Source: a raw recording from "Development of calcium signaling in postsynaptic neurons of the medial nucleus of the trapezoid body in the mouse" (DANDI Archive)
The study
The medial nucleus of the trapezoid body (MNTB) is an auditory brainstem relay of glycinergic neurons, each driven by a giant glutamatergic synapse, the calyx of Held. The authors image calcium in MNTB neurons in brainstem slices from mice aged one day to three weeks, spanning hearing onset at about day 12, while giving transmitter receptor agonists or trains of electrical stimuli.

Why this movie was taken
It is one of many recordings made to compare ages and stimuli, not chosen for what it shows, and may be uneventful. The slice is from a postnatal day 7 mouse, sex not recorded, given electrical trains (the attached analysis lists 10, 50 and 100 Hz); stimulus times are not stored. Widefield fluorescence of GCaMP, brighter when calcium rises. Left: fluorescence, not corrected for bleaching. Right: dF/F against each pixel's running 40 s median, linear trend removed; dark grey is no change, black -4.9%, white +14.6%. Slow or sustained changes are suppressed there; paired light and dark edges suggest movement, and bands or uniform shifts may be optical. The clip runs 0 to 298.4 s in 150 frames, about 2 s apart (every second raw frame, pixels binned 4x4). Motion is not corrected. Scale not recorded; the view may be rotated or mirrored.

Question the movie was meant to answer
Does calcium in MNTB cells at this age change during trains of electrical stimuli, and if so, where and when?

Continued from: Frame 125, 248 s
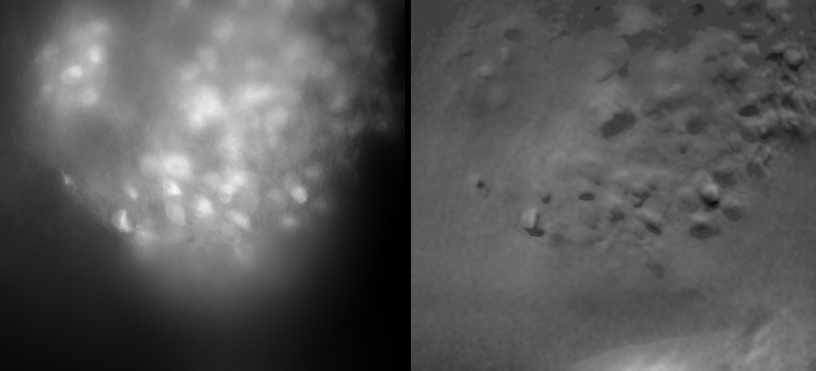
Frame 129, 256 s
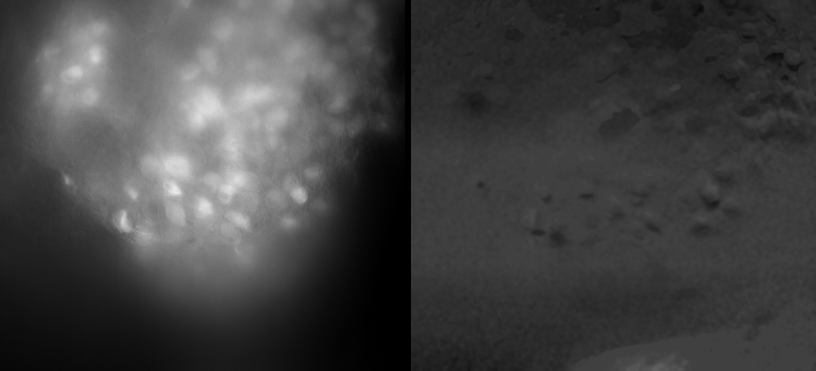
The MNTB population is returning to rest with no second rise, but individual neurons recover unequally. The two deep cells that flashed and faded are close to their earlier level by 256 s, which fits calcium entry that was brief and then cleared. A mid-group neighbour and cells in the smaller cluster and near the outer flank stay brighter than before 240 s, the last of them still climbing. Sustained calcium loading is plausible there, with changed focus after the slice's jump as the alternative. The slight brightening at 250 s and strong darkening at 256 s cross tissue and empty background alike, so they are optical.

The paired edges on the sharp slice-edge, tip and flank cells weaken steadily. The slice has crept back only about a tenth to a sixth of its jump by 256 s, so most of this is the running baseline absorbing a lasting displacement.

Two small areas darken by 254 to 256 s: a blurred round spot beside the smaller cluster's bright cells, and a spot next to the bright slice-edge cell. Earlier dark spots preceded slow single-cell rises, and raw fluorescence at both is already creeping up, so these may be more cells starting to load calcium rather than losing it.

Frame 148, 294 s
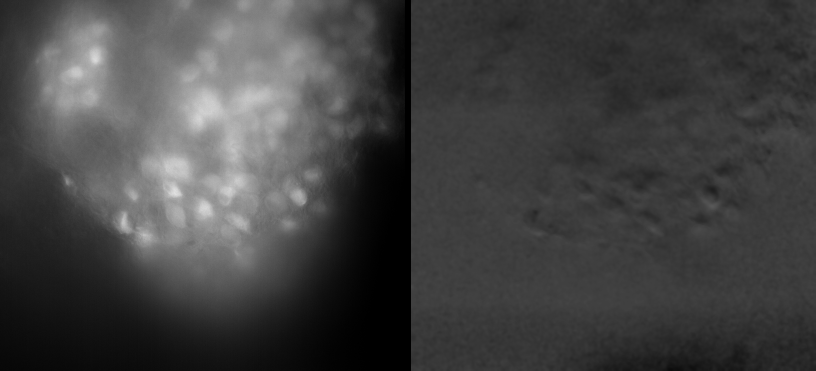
The MNTB shows no further shared rise from 256 to 294 s, but several single neurons keep gaining. The two spots that were dark at 254 to 256 s, one beside the bright slice-edge cell and one in the smaller cluster, both climb steadily in raw fluorescence until about 280 s and then hold, even though their dF/F simply fades to neutral. A third, near the outer flank, rises until about 268 s and stays up. A mid-group neuron that brightened at 240 s also remains raised. The two deep cells that flashed and faded stay down. Slow, maintained calcium loading now affects more cells than before the shared rises, which fits failing extrusion or stress after strong activity. Because the slice was displaced, altered focus could account for part of it.

The slice creeps slowly back toward its tip throughout, recovering about half of its jump by 294 s without any step. Paired edges on the sharp cells vanish by 268 s and return faintly by 282 to 288 s; slow creep and the baseline running out of later frames explain them. The bands at 268 to 276 s are optical.

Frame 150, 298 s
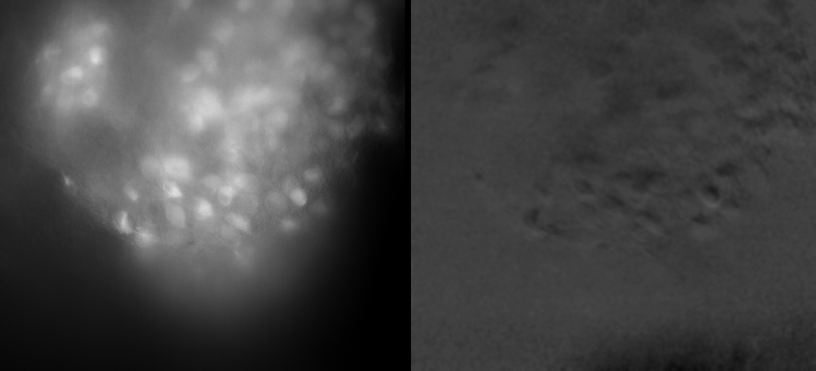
The MNTB neurons end the recording with no new shared rise: no somata brighten together between 294 and 298 s, and the neurons that had slowly gained fluorescence simply keep most of it. The 296 s darkening crosses tissue and background in a straight-edged band and is gone by 298 s, so it is optical. Sharp cells at the tip, slice edge and outer flank deepen their dark sides slightly, and a small spot on the slice-edge cell nearest the smaller cluster also darkens. Slow creep of the slice explains this better than many cells losing calcium, especially as the running baseline is one-sided at the end of the clip.

The clip stops just before a next rise would fall due near 300 s. The second recording from this animal runs past that time and shows neither a rise nor a jump there, so the series probably held three events, near 120, 180 and 240 s. That matches the three train frequencies listed for this experiment. Driven calcium entry is therefore the best reading of the last two, with the same deep cells responding in both, although the missing stimulus record leaves it unproven.

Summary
MNTB neurons relay fast auditory signals. Calyx of Held input releases glutamate and makes them spike; calcium probably enters through voltage-gated channels and NMDA receptors, and pumps and exchangers then clear it. Two shared rises stand out. Near 182 and 240 s the whole MNTB brightened within about 2 s, by about a tenth in raw fluorescence, and lost half of the gain in roughly 5 s. Several deep neurons rose further than the haze. Two of them, one mid-group and one at the far edge of the view, flashed in both episodes, more strongly in the second, and recovered. Others stayed bright. A much weaker, diffuse rise came at 120 to 126 s. The slice jumped away from its tip with each large rise, by under a tenth and then about a quarter of a cell width, and crept back. Between and after these events, scattered neurons gained fluorescence one by one and stayed bright for tens of seconds or more: on the flank and beyond the tip (20 to 38 s), at the tip (46 to 64 s), in the smaller cluster (76 to 96 s), four or more between 110 and 170 s, and several after 240 s.

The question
The answer is probably yes. Calcium rises across the MNTB near 182 and 240 s, most clearly in a few deep neurons in the middle of the main group and at the far edge of the view, and perhaps weakly at 120 s. A second recording from this animal brightens at 180 and 240 s, with a weak step near 120 s and none at 300 s. Three events a minute apart fit the three train frequencies listed, and growth from first to later events would fit rising frequency, but the order is a guess. Fluorescence rose before most of the movement, so movement is not the cause, though it distorts cell outlines. Stimulus times are missing, frames 2 s apart cannot resolve onset, and widefield haze hides which out-of-focus cells respond; some added light cannot be excluded. The sharp edge and tip cells gain no more than the haze around them, so no response of their own is shown.

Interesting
1. Scattered neurons gained fluorescence one by one and kept it, and several deep ones did so after the shared rises. This could mean failing calcium extrusion after slicing injury or strong activity. In neonatal cortical slices, calcium-loaded neurons are commonest near the cut surface and do not join evoked activity (PMC11232372). Confidence is high that the gains are local and lasting, moderate that they are calcium rather than swelling or focus. A calcium-insensitive red marker, focal stacks and a dead-cell dye would test this.

2. Deep neurons responded where sharp, superficial-looking cells did not clearly do so. Surface cells may be injured or already calcium-loaded, or their axons cut. Confidence is moderate that they lack a large response, low about why. Glutamate puffs would test their responsiveness; afferent stimulation with patch recording would test their inputs.

3. The slice jumped with the large rises, here and in the second recording, more at 240 than at 180 s. In other slices, stimulation changes light scattering, generally attributed to cell swelling (PMC3585794); a disturbance at the electrode could also do it. Confidence is high in the timing, low in the cause. Logged stimulus times, stimulation away from the tissue, and blocking spikes with tetrodotoxin or AMPA and NMDA receptors would separate movement, light and synaptic calcium.

